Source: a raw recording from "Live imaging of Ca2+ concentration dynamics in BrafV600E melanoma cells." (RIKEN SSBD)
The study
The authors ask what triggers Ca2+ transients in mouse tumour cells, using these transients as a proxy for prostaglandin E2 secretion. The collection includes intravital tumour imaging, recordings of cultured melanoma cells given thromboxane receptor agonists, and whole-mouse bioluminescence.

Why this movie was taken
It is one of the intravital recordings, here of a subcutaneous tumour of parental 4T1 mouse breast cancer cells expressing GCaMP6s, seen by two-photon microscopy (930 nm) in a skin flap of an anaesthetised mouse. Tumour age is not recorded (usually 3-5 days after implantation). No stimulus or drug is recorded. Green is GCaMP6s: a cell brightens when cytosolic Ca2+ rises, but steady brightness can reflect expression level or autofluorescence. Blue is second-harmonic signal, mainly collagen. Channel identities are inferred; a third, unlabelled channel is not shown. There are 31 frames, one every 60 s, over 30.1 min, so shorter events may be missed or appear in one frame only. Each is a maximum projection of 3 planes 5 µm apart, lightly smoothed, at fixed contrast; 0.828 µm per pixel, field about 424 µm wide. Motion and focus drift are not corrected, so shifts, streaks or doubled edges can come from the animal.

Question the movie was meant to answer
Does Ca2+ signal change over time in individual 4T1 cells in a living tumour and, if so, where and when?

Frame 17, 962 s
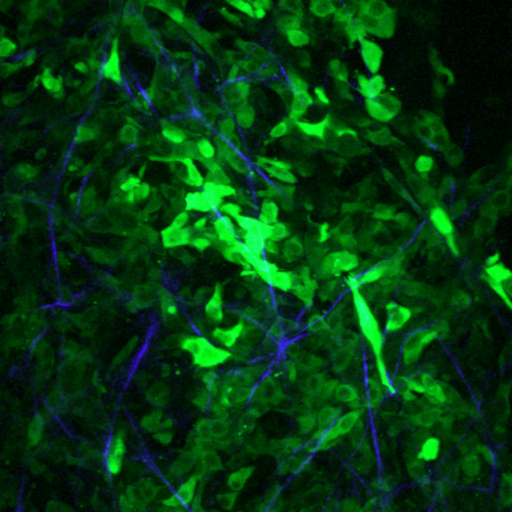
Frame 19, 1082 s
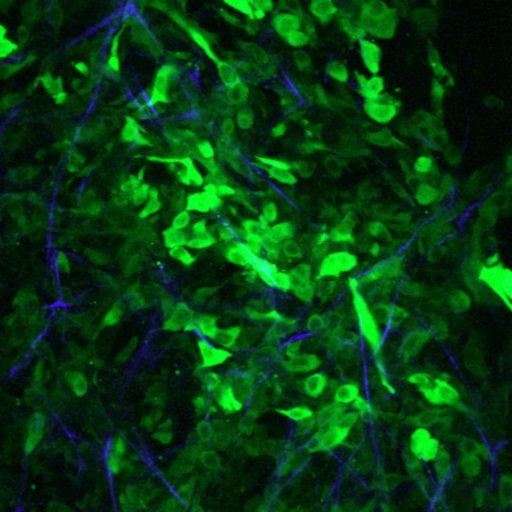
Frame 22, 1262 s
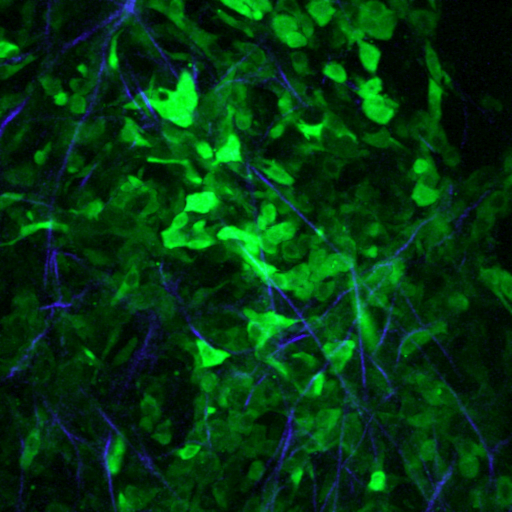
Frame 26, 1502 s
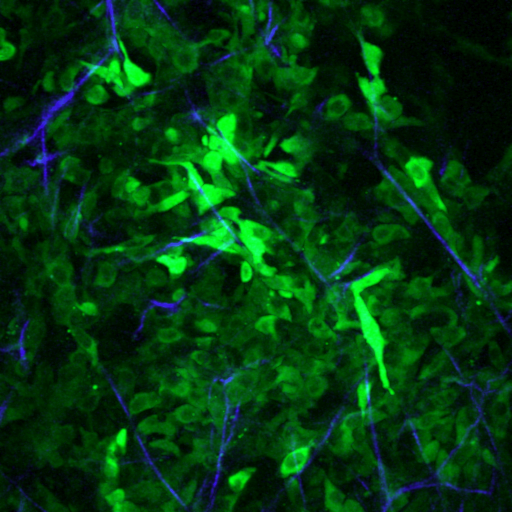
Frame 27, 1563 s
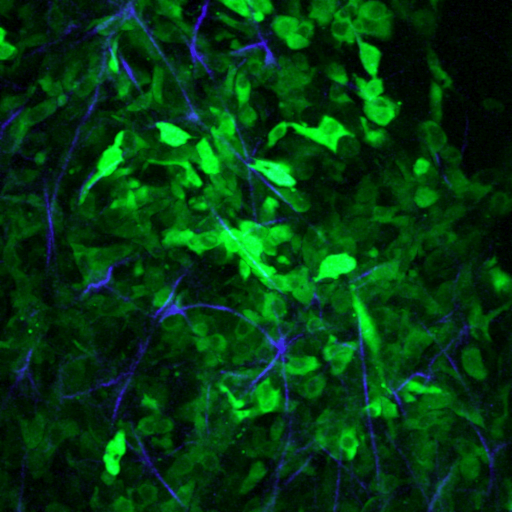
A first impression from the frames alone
Possible delayed relay: a neighbour lights one sample after each of the oval cell's last two Ca2+ rises ends. Seen: the oval cell is bright at 1082-1142 s and dim at 1202 s, when a compact angular body at the spindle's tip is intensely bright. It is bright again at 1563-1623 s and dim at 1683 s, when an angular body at about the same place is bright again. The tip cell is absent at 1262 s, although collagen barely changed from 1202 s, and absent at 1563 s, which matches 1683 s in depth, so its fall at 1202 s and its rise at 1683 s are unlikely to be depth effects alone. The notes treat the cells as independent. Known: released ATP or prostanoids can raise Ca2+ in neighbours with a delay. Inference: a slow paracrine or contact relay between two cells, which a search for spreading fronts would miss. Only two pairings support it and they were found after the fact; brightening of the nearby rod-shaped cell at 902 s, after the first rise, coincides with a depth change.

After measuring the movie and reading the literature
Two neighbouring flashes, probably a timing coincidence
In a living mouse breast tumour one cell twice lit up a minute after its neighbour went dim, but across 169 flashing sites in the same movie neighbours follow each other at this delay no more often than chance, so nothing here shows a signal passed between the two cells.

First, what speaks against the relay: the one-minute neighbour delay is no commoner than chance in this movie, one of three donor rises went unanswered, and no blocker, faster recording or second movie was available to test a cause.

Seen: an oval cell is bright in frames 15, 19-20 and 27-28. An angular cell beside the spindle's tip, about 12 µm away edge to edge, is bright in frames 21 and 29, rising from 0.15-0.21 to about 0.9. It is the same cell twice, with outlines overlapping at IoU 0.81, and it is separate from the spindle. So 2 of 2 tip flashes follow an oval rise, and 2 of 3 oval rises are followed. The first flash sits in slow focus drift without a jump. The second falls in a frame at a different depth, but a similar-depth frame, 18, shows the cell dim, and frame 30 shows it brighter than the similar frame 28. A real rise is likely both times; that it is Ca2+ is inferred from the indicator.

Is the order meaningful? Named in advance, it would have a probability near 0.018. It was not. Among 169 flashing sites there were 234 such one-frame successions between sites within 50 µm, against 234 with positions permuted. At this pair's own distance there were 2 equally clean pairs among 786, against 1.8 expected, and at least one turns up in 83% of permutations. No choice of threshold, distance, fragment merging or removal of depth-shifted frames gave an excess. The test has power: relays implanted in 20% of events were always detected, and in 10% in 77% of runs, though at 5% in only 34%.

One measurement complicates 'independent'. Neighbouring sites start in the same frame more often than expected (176 against 124 within 35 µm, p 0.001). Merging fragments weakens this to p 0.08 at the same threshold, though not at the lowest one (p 0.007). Split cells and focus may explain part of it; local synchrony is untested here and is not the claimed delay.

Maximum projection leaves physical contact unknown, and one-minute sampling may hide the true order. Neither processing step would create these cell-shaped flashes.

The nearest paper I opened describes ATP-dependent Ca2+ signals between cultured breast cancer cells after wounding. Purinergic waves measured in microglia move at about 10 µm/s, so a minute is slow for this gap. The group's PGE2 work reads out PKA, not Ca2+, and did not see that spread in melanoma. The source paper could not be found.

Verdict: real flashes in one pair of cells; a link between them is not shown. I give a rare relay about 5%.

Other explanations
1. Slow paracrine or contact relay, oval to tip (about 6%).
For: 2 of 2 tip flashes; edge gap about 12 µm.
Against: no population excess; 1 of 3 oval rises unanswered. A purinergic wave in cultured microglia runs at about 10 µm/s, which would cover the gap in seconds (inference). Relays rarer than about 5-10% of events are not excluded.

2. Common local driver reaching the two cells at different times (about 6%).
For: same-frame onsets are in excess among near sites: within 42 px, 176 against 124 expected, p 0.001, and 116 against 80, p 0.007, without depth-shifted frames.
Against: when fragments are merged at 15 px the excess weakens (82 against 65, p 0.08; threshold 0.30 still p 0.007, threshold 0.45 p 0.04), so split cells and focus explain part. It is at zero delay, not the claimed one.

3. Depth change creates one of the flashes (about 3%).
For: frame 29 differs in depth from both neighbours.
Against: frame 18, similar in depth to 29, shows the cell dim, and frame 30 shows it brighter than the similar frame 28. The frame-21 flash has no focus jump.

4. Tip body is part of the spindle, rod or oval cell: rejected by repeated shape and dark gap.

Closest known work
- PMC5982755 (opened, passages), nearest. Same: breast cancer cells pass Ca2+ signals to neighbours, needing extracellular ATP and P2Y2. Differs: human cells in culture, wound-triggered, wave over many cells. Left as new if real: an unprovoked, minute-late, one-to-one relay in a living 4T1 tumour, which this movie does not establish.
- PMC10945702 (opened, passages). Same: a Ca2+ transient in one cell affects neighbours through PGE2. Differs: PKA readout, MDCK and epidermis, about one transient in ten effective; simultaneous transients in adjacent cells counted as one.
- PMC5553643 (opened, passages). Same: ATP/ADP Ca2+ waves between separated cells. Differs: microglia, mechanical trigger, about 10 µm/s.
- PMC7891116 (not opened; abstract). Infected cells signalling to surrounding cells by purinergic messengers.
- PMC11496778 (not opened; abstract). PGE2 from single cells, PKA readout.

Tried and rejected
- Tests that could not be run: COX, thromboxane-receptor or P2Y blockade; PGE2 or ATP sensor; 1-2 s imaging; single planes; a second movie.
- Reverse direction, tip to oval: 0 hits.
- Onset-to-onset lags 1 and 2: 230 and 227 against 230 and 223 expected.
- Same-frame onsets: 300 against 251 within 60 px, p 0.03; stronger within 42 px, weaker with merged fragments. Not the claim under test.
- Oval cell as donor to distant sites: 2-3 others, 123-243 µm away, also have at least 2 hits, but include extra onsets and coincide with depth-shifted frames 16 and 29, so they match less cleanly than the tip cell.
- Field-wide flash: on-pixels lowest in frame 21 (6,047) and 10,371 in 29, so no common flash explains both.
- Raw-data processing: maximum projection of 3 planes could superimpose cells at different depths, so physical contact is untested; smoothing, gamma and 8-bit clipping cannot make a cell-shaped flash or shift its frame. One-minute sampling could hide the true order of brief events.
- Sites are automatic bright regions, not hand-traced cells. 'Not real' refers to the relay as an established link; the flashes themselves are real.

